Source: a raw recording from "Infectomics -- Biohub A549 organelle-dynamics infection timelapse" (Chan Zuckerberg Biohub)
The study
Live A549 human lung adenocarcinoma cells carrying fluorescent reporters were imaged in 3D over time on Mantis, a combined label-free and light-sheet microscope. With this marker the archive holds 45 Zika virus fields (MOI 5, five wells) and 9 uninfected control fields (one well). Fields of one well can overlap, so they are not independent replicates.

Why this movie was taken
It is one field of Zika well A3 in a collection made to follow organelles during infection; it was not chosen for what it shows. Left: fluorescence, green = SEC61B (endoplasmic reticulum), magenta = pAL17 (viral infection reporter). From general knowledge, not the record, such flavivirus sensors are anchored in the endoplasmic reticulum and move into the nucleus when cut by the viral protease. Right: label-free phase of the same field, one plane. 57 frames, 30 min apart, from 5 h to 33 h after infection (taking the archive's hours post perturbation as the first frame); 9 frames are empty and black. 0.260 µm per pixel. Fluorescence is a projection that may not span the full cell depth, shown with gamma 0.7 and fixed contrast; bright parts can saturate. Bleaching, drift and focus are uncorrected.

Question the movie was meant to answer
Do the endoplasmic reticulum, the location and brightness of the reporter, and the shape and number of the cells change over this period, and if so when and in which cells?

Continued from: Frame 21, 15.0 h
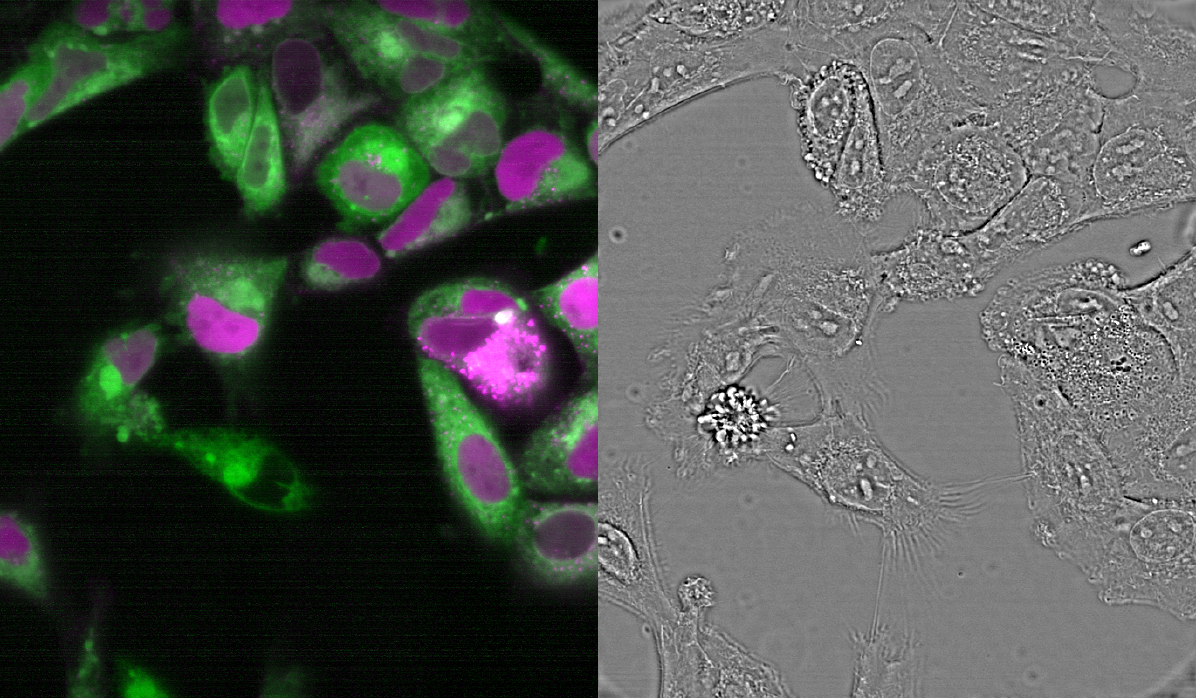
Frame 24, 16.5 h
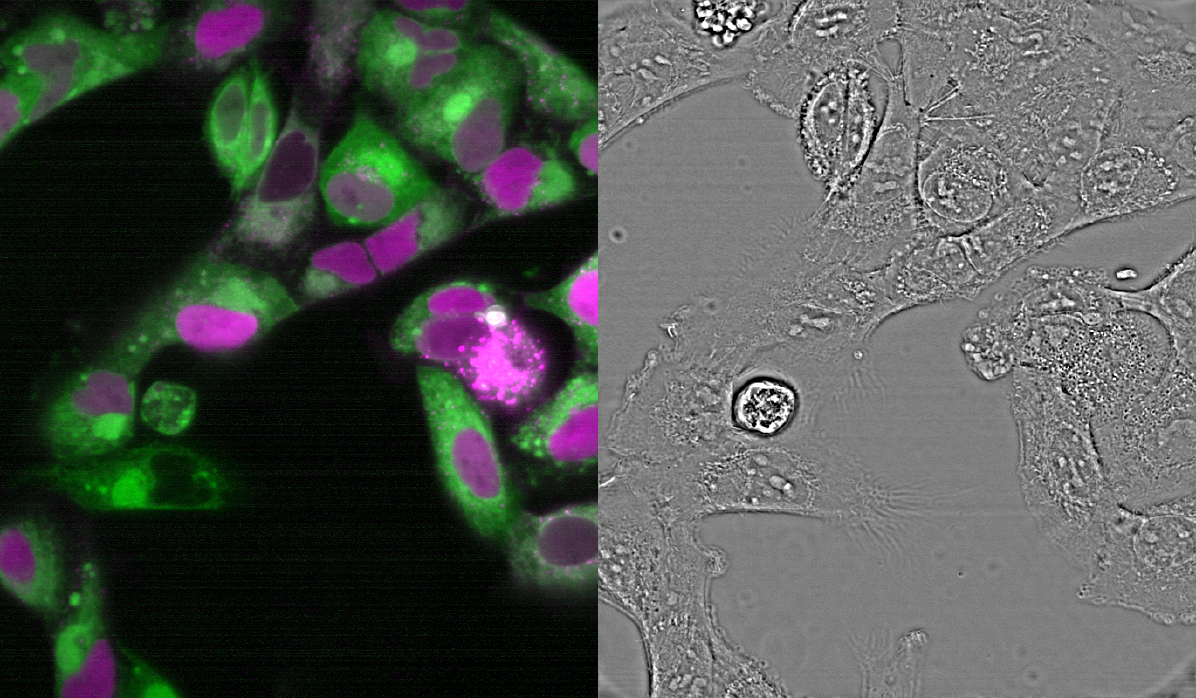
The SEC61B condensation beside nuclei is proving stable and is spreading through the culture. The left cell of the central pair and the SEC61B-rich cell both keep a dense ball against the nucleus while they move, so it is not a passing effect of shape. In the upper group, one loose patch tightens into a compact ball by 16.5 h, and a cell entering from below carries one, with a small clear centre, beside a nucleus several times richer in pAL17 than its cytoplasm. Such a ring matches the toroidal viroplasm described in other Zika-infected cells (PMC8699624). Overexpression alone is unlikely, because uninfected cells with the same markers do not form stable balls.

In the central pair, nuclear pAL17 has levelled off in brightness while the cytoplasm keeps fading. In the upper-group cell whose ER patch tightens, nuclear pAL17 has climbed by about two thirds since 13.5 h, so its protease switch is later than its neighbours'.

The dying cell's blebs enlarge by 15.5 h, then give way to one smooth sphere by 16 h, with SEC61B broken into a coarse mesh. Fused or swollen blebs fit late apoptosis passing into secondary necrosis. Neighbours spread around the corpse, without visible engulfment.

At the upper edge, another cell whose nucleus already lay in separate rounded pieces at 15.5-16 h becomes a cluster of blebs by 16.5 h, probably a second death.

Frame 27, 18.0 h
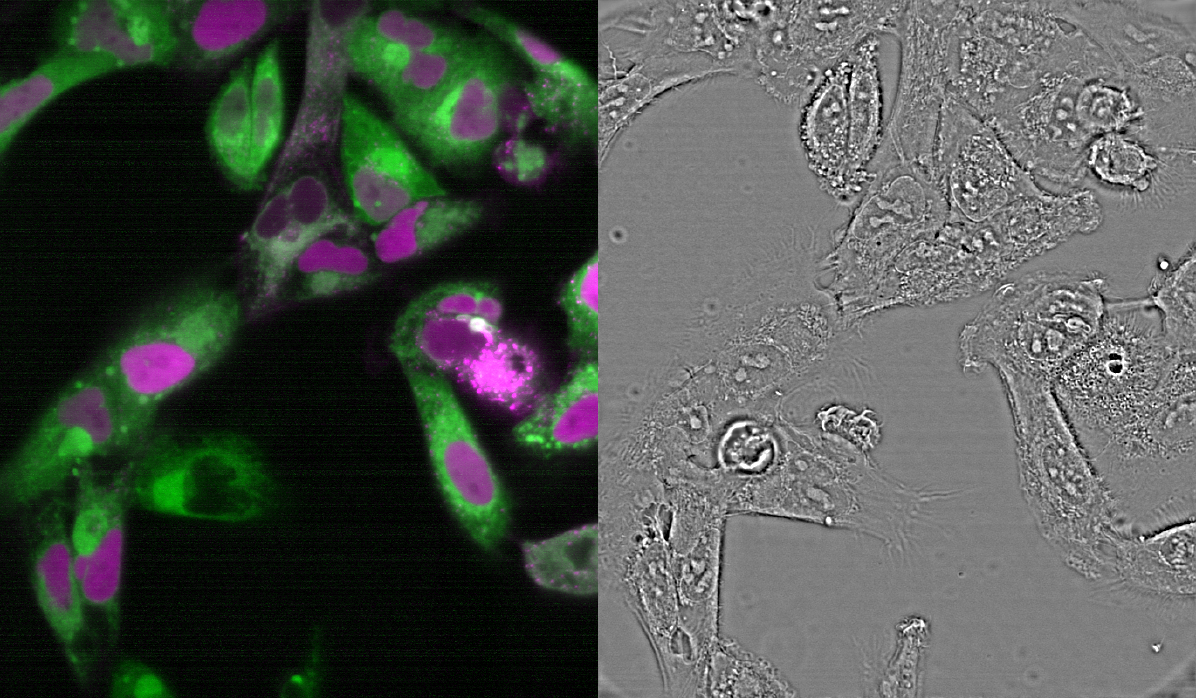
Mitosis goes ahead in a cell that already has a compact SEC61B mass, so this ER condensation does not by itself block division. In the right of the upper group, a spread cell with a pAL17-filled nucleus rounds up by 17 h. Its pAL17 disperses into the cytoplasm and puncta while dark patches appear, probably chromosomes after envelope breakdown. At 17.5 h phase shows a central bar, probably a metaphase plate, and by 18 h there are two compact bodies. The SEC61B mass survives rounding and lies mainly in the lower body, so its inheritance may be unequal; re-spreading should confirm division. The nucleus had more than doubled its pAL17 since 5 h, so this was probably an infected cell dividing.

The central pair and SEC61B-rich cell keep their condensed ER. The pair's nuclei no longer brighten, but the upper-group cell with the newly compacted ball does: its nucleus goes from about one and a half to three times its cytoplasm between 16.5 and 18 h. The corpse loses SEC61B by 17.5 h but persists in phase, probably through lysis or protein degradation; engulfment is not established.

In the pAL17-overloaded cell, a vacuole-like gap opens within the puncta by 17.5 h. The dim nucleus in the upper strand becomes lobed by 18 h, perhaps squeezed by the condensing ER or cytoskeleton. Its pAL17 stays no brighter than its cytoplasm, so lobing does not need detectable protease activity.

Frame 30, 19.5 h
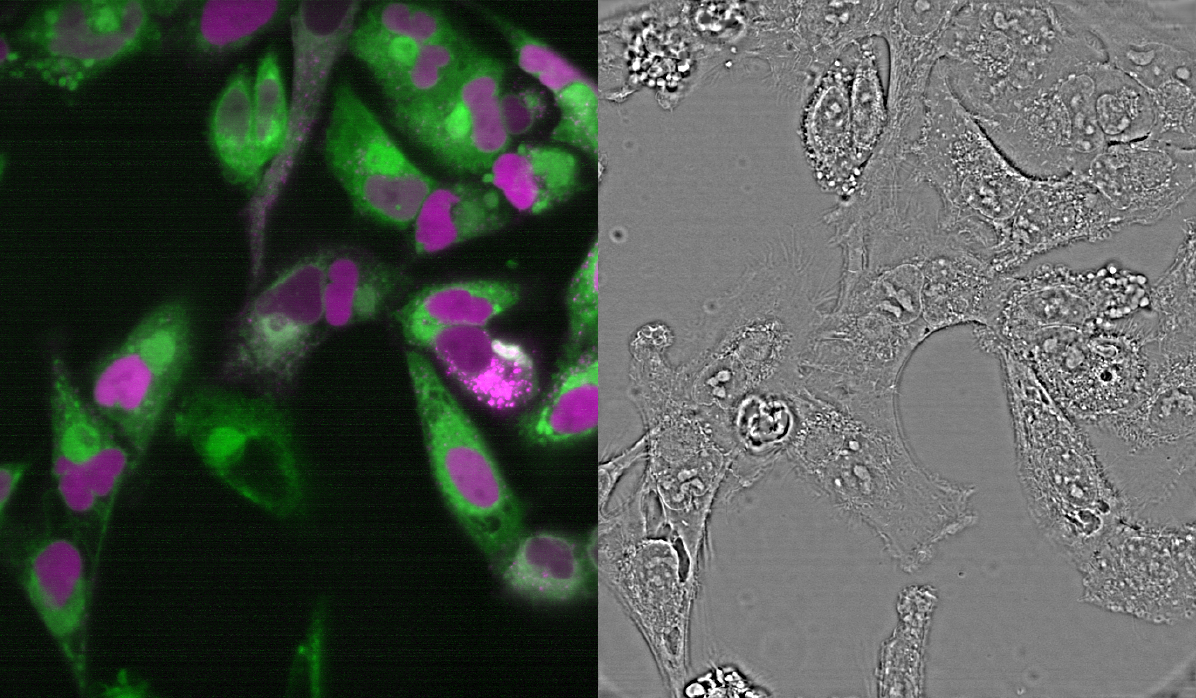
Cell death continues alongside proliferation. At the upper-left margin a cell is still spread at 18.5 h, its nucleus about four times richer in pAL17 than its cytoplasm, up from parity at 11.5 h. By 19 h it has retracted against its neighbour as large blebs containing SEC61B around broken nuclear signal; by 19.5 h it is a blebbed cluster that has lost most of that signal, so it is probably apoptotic and was probably infected. The neighbour it touches stays spread, its nucleus curled around a compact SEC61B ball. Another blebbed cell at the lower edge may be dying or dividing.

The division is confirmed, with unequal daughters: the lower re-forms a bright pAL17 nucleus beside the SEC61B mass, while the upper has a dim nucleus and little SEC61B. Uneven partition explains this without new protease activity.

Survivors tighten their ER further. The central pAL17-bright cell packs its loose patch into a ball and gains a notched nucleus as its partner crawls away; the cell below keeps its ER ball, with a small clear centre, against an increasingly lobed nucleus. ER pressure or traction could deform both. By contrast, the upper strand's lobed dim nucleus is smooth by 18.5 h although its ER patch remains, so condensation alone did not hold it lobed.

In the pAL17-overloaded cell, a patch rich in both markers enlarges, suggesting reporter-ER aggregation; its nucleus stays dim.

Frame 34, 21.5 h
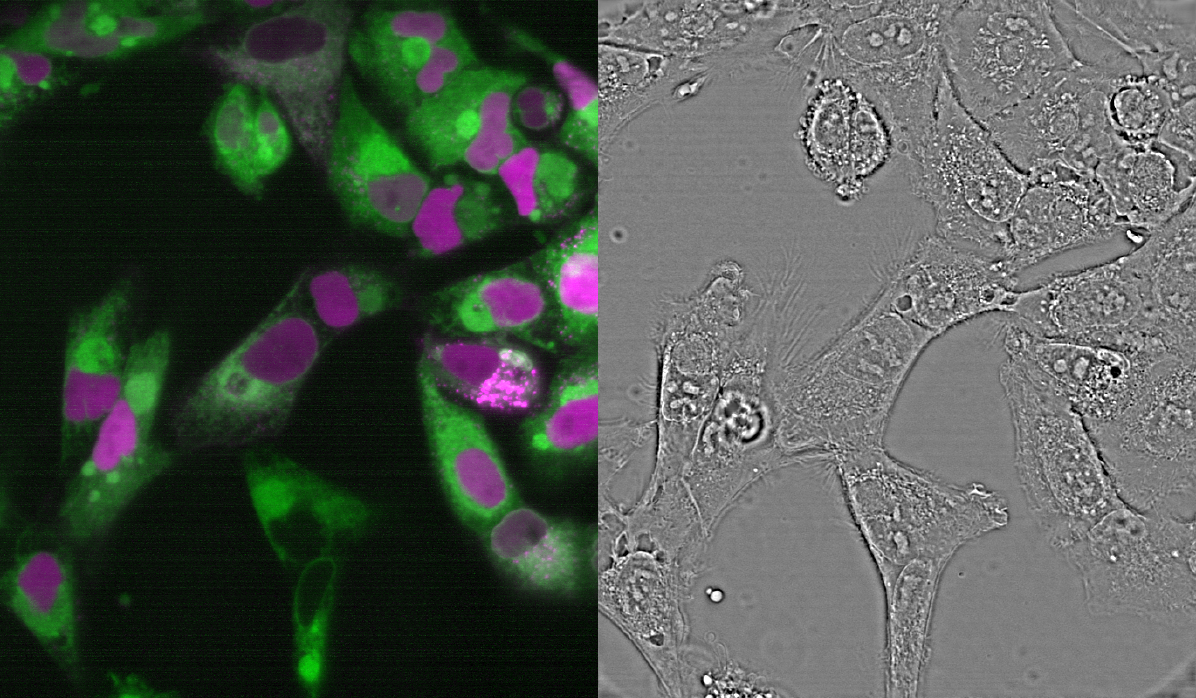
The condensed ER looks stable while nuclei keep changing shape. In the left-hand pair, the lower cell's lobed nucleus becomes blocky and less cleft as its partner slides alongside, yet its ER mass remains; the cell above the pAL17-overloaded one likewise loses its nuclear notch but keeps its ER ball. Changing traction or crowding therefore probably contributes to the lobing.

The unequal sisters both round up. The SEC61B-rich one has its pAL17-filled nucleus flattened into a waisted bar against its ER mass; the dim one becomes a sphere. The small pair of sisters beside the upper group also contracts, with shrinking nuclei and a knobbly edge. Detachment or early death is possible.

At the upper-left margin the blebbed cluster drifts off as a separate body by about 20.5 h, fitting a detached apoptotic corpse, while the cell beside it remains spread with its nucleus curled around the ER ball. The lower-edge cell stays blebbed, favouring death.

Reporter relocation is now reaching late cells. In the upper-group daughter of the 10.5 h division, nuclear pAL17 reaches more than twice its level just after that division. The dim strand cell, whose nucleus was no brighter than its cytoplasm at 19.5 h, begins to shift too. Earlier cells are on a plateau, as expected once most of the anchored reporter has been cut. A very bright nucleus enters at the right edge, its history unseen.

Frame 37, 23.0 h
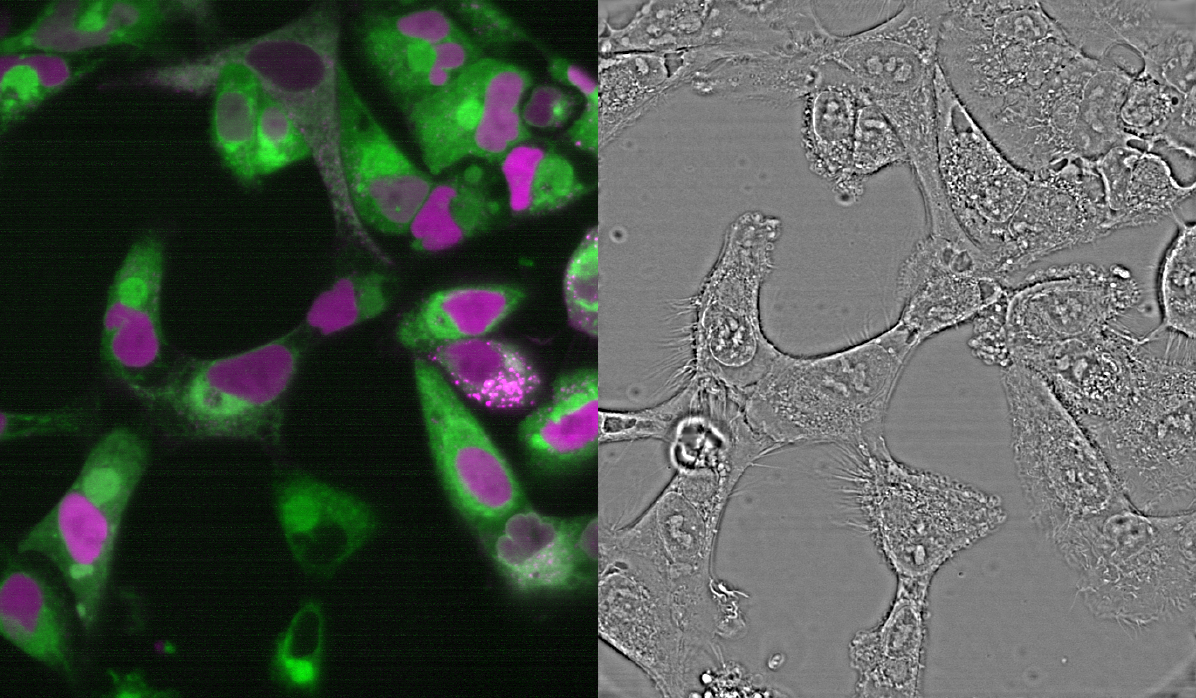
Traction is now a stronger explanation for the nuclear lobing. As the left-hand pair parts by 22.5 h, the upper cell narrows, leaving retraction fibres, and its blocky nucleus becomes deeply creased and then hooked beside an ER ball that persists throughout. The dim-nucleus cell below the pAL17-overloaded one also becomes many-lobed by 23 h without a compact ER ball, so condensed ER is not required.

The very bright cell at the right edge probably enters mitosis: by 23 h it is rounded in phase and its pAL17-filled nucleus is gone, leaving mixed, speckled signal. Death remains possible, since only part of it is in view.

Rounding elsewhere was partly reversible. The small sisters beside the upper group flatten against their neighbour with clear nuclei, arguing against the early death I suggested; the SEC61B-rich unequal sister re-spreads too, while its dim sister stays compact. In the pAL17-overloaded cell, puncta loosen and the mixed patch fades, but its nucleus does not clearly brighten.

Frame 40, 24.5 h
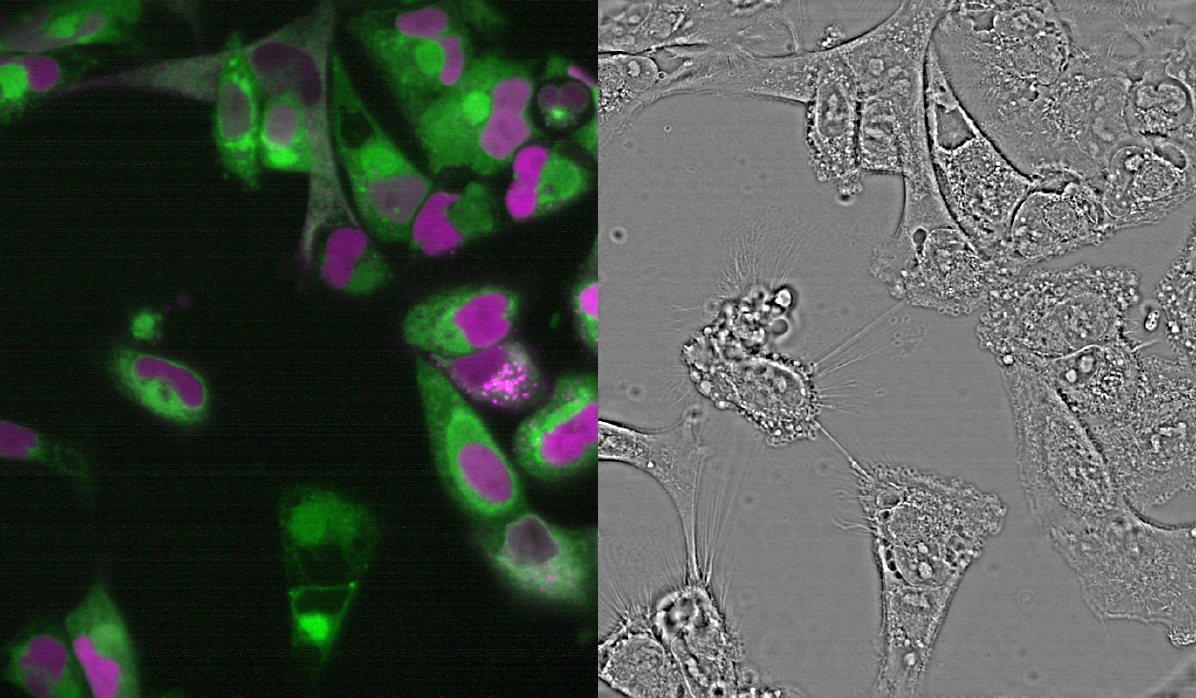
A cell with condensed ER now dies, the first such death seen through in this movie. The upper cell of the left-hand pair still has a pAL17-filled nucleus at 23.5 h, smoother than before. By 24 h its body is a narrow tube and its nucleus a small remnant; by 24.5 h it is a cluster of blebs. This looks like apoptosis. The ER ball outlasts most of the nuclear signal, so it is a durable structure. The cell arrived with its reporter already several times brighter in the nucleus than in the cytoplasm and kept that balance until it died, unlike uninfected cells, where nuclei stay dimmer. Zika toxicity is therefore the likeliest cause, though lost adhesion could also kill.

Its neighbour abruptly releases its attachments at 24 h, leaving retraction fibres, and its nucleus bends around the ER mass. That nucleus remains intact, so it is contracting, not clearly dying.

The right-edge cell has divided: at 23.5 h it is two rounded, blebbing bodies, and a pAL17-filled nucleus is back by 24.5 h. Even a cell with very strong nuclear reporter can therefore still complete mitosis.

The many-lobed dim nucleus smooths, so that distortion was reversible. The two SEC61B-rich cells meet, and the lower one's nuclear envelope flattens toward the contact, probably under compression.

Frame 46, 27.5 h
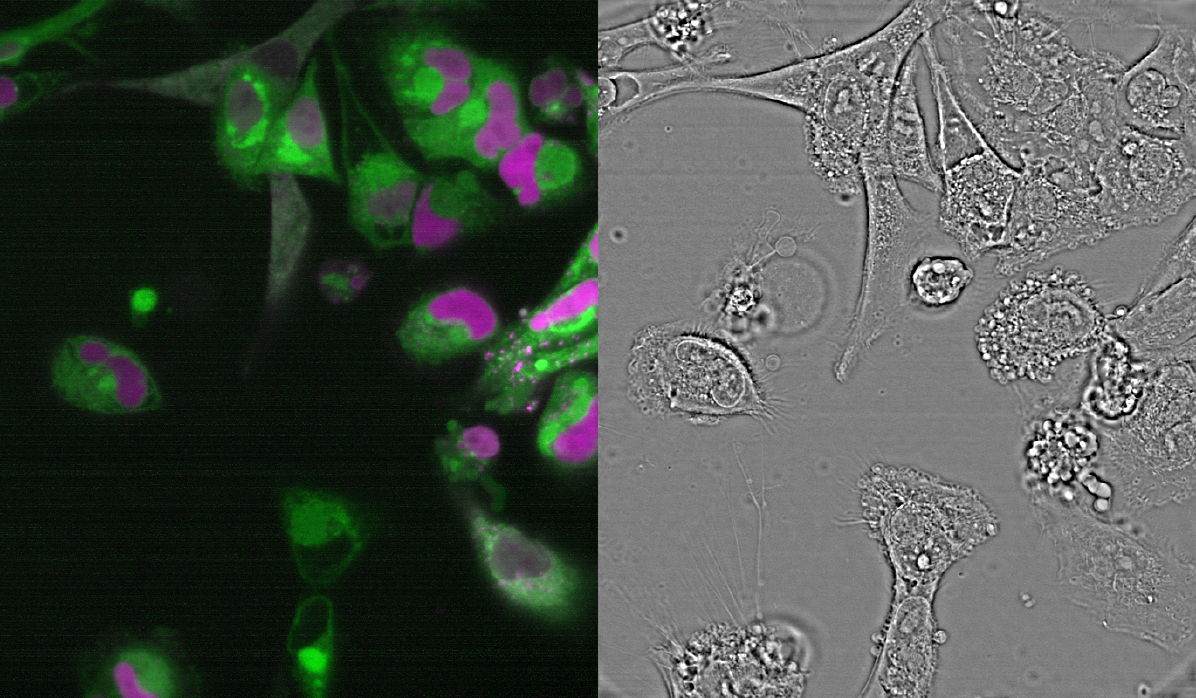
Cell death now comes in a cluster, with three neighbouring cells collapsing within about two hours. The pAL17-filled cell below the upper strand shrinks at 25.5 h and is blebs by 26 h, its nuclear signal dispersed. The pAL17-overloaded cell rounds at 25.5 h and then loses its distinct nucleus. The elongated cell below still looks healthy at 26.5 h, but by 27 h it is fragmented around a small, rounded pAL17 remnant. This fits apoptosis. Late Zika toxicity is the likeliest common cause. The elongated cell's nuclear pAL17 had doubled since 5 h, from below its cytoplasm to more than five times above it, and the first cell's nucleus was also about five times its cytoplasm. The overloaded cell's nucleus did not clearly brighten, so it is less informative, and death signals from neighbours could have contributed. The elongated cell had no compact ER ball, so that ball is not a necessary prelude.

The overloaded cell's puncta end up over an incoming neighbour, but its corpse persists in phase, so overlap is as likely as uptake. The earlier corpse swells a thin balloon by 26 h, probably secondary necrosis, and keeps its SEC61B ball.

That corpse's former neighbour re-spreads with a two-lobed nucleus, so its contraction was reversible. Its nucleus, dim for the first 20 h, now clearly exceeds its cytoplasm in pAL17, a late switch. The SEC61B-rich pair stretches apart, and the lower nucleus elongates, supporting earlier compression.

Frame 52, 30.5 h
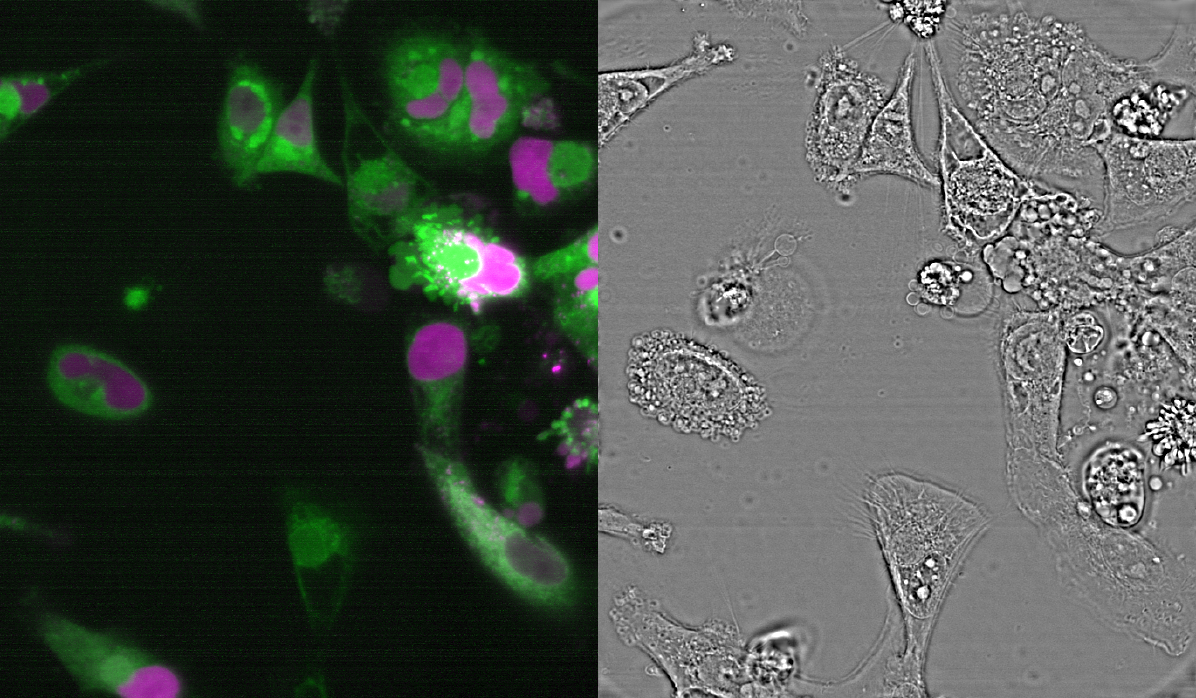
Cell death now dominates. The pAL17-filled cell below the upper group keeps its ER ball and notched nucleus until 29.5 h, its nucleus by then many times richer in pAL17 than its cytoplasm. It then shrinks within 30 min, loses its nuclear signal and is blebs by 30.5 h, probably as membranes fail. A small upper-group cell and one at the right edge also become blebbed, and the right-edge cell's reporter breaks into patches. The weakly labelled strand cell pulls in its long tail by 29.5 h and is probably the knobbly body at the upper edge, dying or rounding for mitosis.

A very bright migrant crawls in, carrying a large SEC61B ball against a lobed pAL17 nucleus, then erupts into SEC61B-filled blebs at 30.5 h. Its nucleus keeps its full signal, unlike the cells that have just died, so contraction during detachment is as likely as early apoptosis. It had strong nuclear signal on entry, so cleavage timing is unknown. Many puncta travel with it, so those I assigned to the overloaded corpse may be its own, or engulfed.

Below, a crescent-shaped nucleus rounds up as its cell elongates and its SEC61B disperses, suggesting that ER indentation is reversible.

